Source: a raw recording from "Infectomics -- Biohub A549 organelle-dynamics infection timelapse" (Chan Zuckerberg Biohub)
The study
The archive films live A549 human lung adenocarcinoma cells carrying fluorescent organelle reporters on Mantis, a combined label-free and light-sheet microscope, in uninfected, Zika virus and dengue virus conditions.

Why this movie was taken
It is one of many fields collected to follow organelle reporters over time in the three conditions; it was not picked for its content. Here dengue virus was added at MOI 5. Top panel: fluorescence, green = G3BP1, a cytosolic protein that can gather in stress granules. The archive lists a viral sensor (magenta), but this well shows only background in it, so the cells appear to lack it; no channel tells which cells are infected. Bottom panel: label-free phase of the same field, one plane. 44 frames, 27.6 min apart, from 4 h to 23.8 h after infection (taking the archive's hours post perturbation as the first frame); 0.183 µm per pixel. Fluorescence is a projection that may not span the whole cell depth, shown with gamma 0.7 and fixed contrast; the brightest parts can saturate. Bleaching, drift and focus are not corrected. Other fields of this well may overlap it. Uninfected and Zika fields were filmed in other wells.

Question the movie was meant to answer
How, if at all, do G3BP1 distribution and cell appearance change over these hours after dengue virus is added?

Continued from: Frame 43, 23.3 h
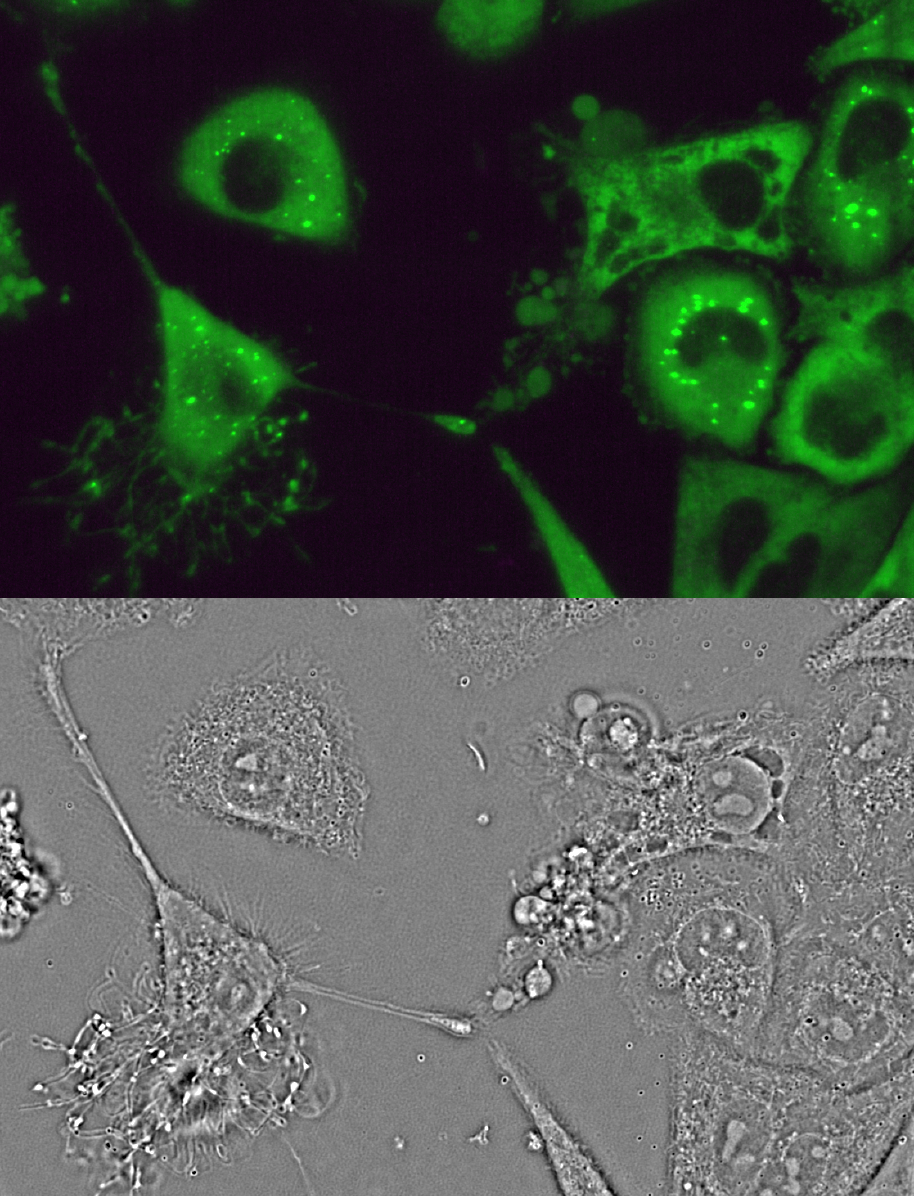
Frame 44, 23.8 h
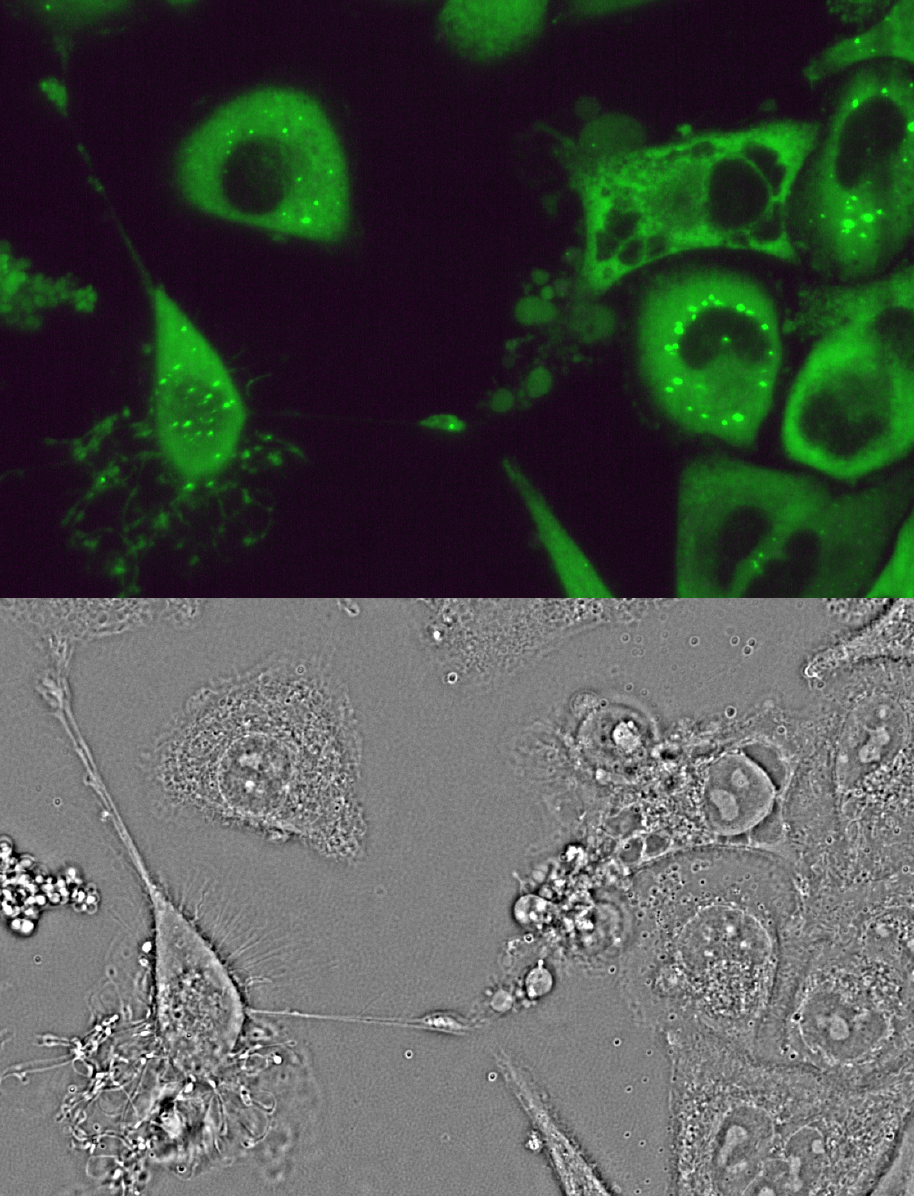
The migrating cell's stress response is consolidating as the cell contracts. Its scattered G3BP1 foci give way to fewer, mostly gathered over the nuclear region, while the body narrows from a triangle to a teardrop and the nuclear void fades, probably because thicker cytoplasm overlies it. Fusion, partial dissolution or crowding by contraction could each explain this. The cell is not blebbing, so it is not visibly dying.

The vacuolated cluster cell's G3BP1-poor spaces enlarge, and phase now shows sharp walls around several, favouring vacuoles over thinned cytoplasm. A few foci reappear between the dim daughters' nuclei, consistent with repeated stress cycling. The indented-nucleus cell keeps its condensates, while the upper isolated cell's look sparser. The dead edge cell resolves into grape-like, G3BP1-containing bodies.

Over the movie, dispersed G3BP1 gave way to asynchronous, sometimes reversible condensation from 11.8 h, and four granule-bearing cells died. Three uninfected fields from another well kept G3BP1 dispersed over the same hours and showed no such deaths, so culture and imaging alone probably do not explain this. Without an infection marker, the infected cells and the pathway remain unidentified.

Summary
G3BP1 is a cytosolic RNA-binding protein that condenses into stress granules when translation initiation stalls and mRNAs leave polysomes. It disperses when translation recovers. From 4.0 to 11.4 h it stayed diffuse in these A549 cells, while four divisions finished by 9.1 h and each pair of daughters rebuilt G3BP1-excluding nuclei. At 11.8 h one cluster cell formed fine puncta, which became fewer and larger by 13.2 h and dissolved by 14.1 h. Other cells followed out of step, including isolated cells from 14.6 h and the migrating cell only at 23.3 h. Coarsening recurred, as expected if small condensates fuse. Some cells cleared their foci, and the upper dim daughter and the outer elongated cell formed them again. Four cells that had carried foci collapsed into blebs, at 16.0, 17.8, 20.6 and 22.4 h, probably by apoptosis, while others kept foci and survived. PKR sensing of dengue RNA, leading to eIF2α phosphorylation, is a plausible driver but was not observed, and reports conflict: one found PKR-dependent eIF2α phosphorylation peaking at 24 h (PMC10653888), another found no eIF2α phosphorylation and suppressed granules in Huh7 cells (PMC5225315).

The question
G3BP1 changes from diffuse (4.0 and 9.1 h) to asynchronous, granule-like foci (14.1, 17.4 and 23.8 h), with reversal in individual cells (13.7 to 14.1 h). Cell appearance also changes: early divisions give way to blebbing deaths (16.0 to 22.4 h) and, in one cell, vacuoles (22.4 to 23.8 h). A count of bright G3BP1 spots, which includes some apoptotic bodies, rose about fivefold here and also rose in a second field of this well and in a field of another dengue well. It stayed nearly flat in three uninfected fields of another well, where cells kept dividing and I saw no blebbing deaths. The response therefore goes with dengue addition rather than imaging or culture alone, though only one uninfected well was compared. Infected cells are unmarked here, so no cell's foci or death can be tied to its own infection, and the foci were not tested for mRNA or other stress-granule proteins. Sampling every 27.6 min may miss short cycles.

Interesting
1. Some cells formed foci, cleared them and formed them again: the upper dim daughter (15.1 to 17.4 h, then 20.6 to 22.4 h) and the outer elongated cell (16.4 to 17.4 h, then from 20.1 h). This suggests repeated translational arrest, and the dim daughter shows that high reporter expression is not required. I am fairly sure of the cycling; sporadically oscillating granules have also been noted in dengue-infected Huh7 cells (PMC5225315). Faster imaging with a translation reporter, in PKR-knockout and uninfected cells, would test the cause.

2. Dying cells dismantled differently: one extended long, beaded processes (22.0 h), while another became grape-like bodies (23.8 h). The interval from first foci to collapse ranged from about 1.4 to 6 h, so granules do not time death. The shapes are clear, but apoptosis is inferred. A caspase reporter, annexin V, and caspase or ROCK inhibitors would test it, with viral antigen staining to ask whether the bodies carry virus.

3. The first cell to form foci, and the first to dissolve them, stayed granule-free for about eight hours and then developed large G3BP1-poor vacuoles beside dead-cell remains. Clearing granules did not mean lasting health. The vacuoles could be swollen endosomes, uptake of debris, or ER-derived vacuolation as reported for Zika. They are convincing, but their origin is unknown. Dextran uptake plus endosome, ER and viral markers would separate these.

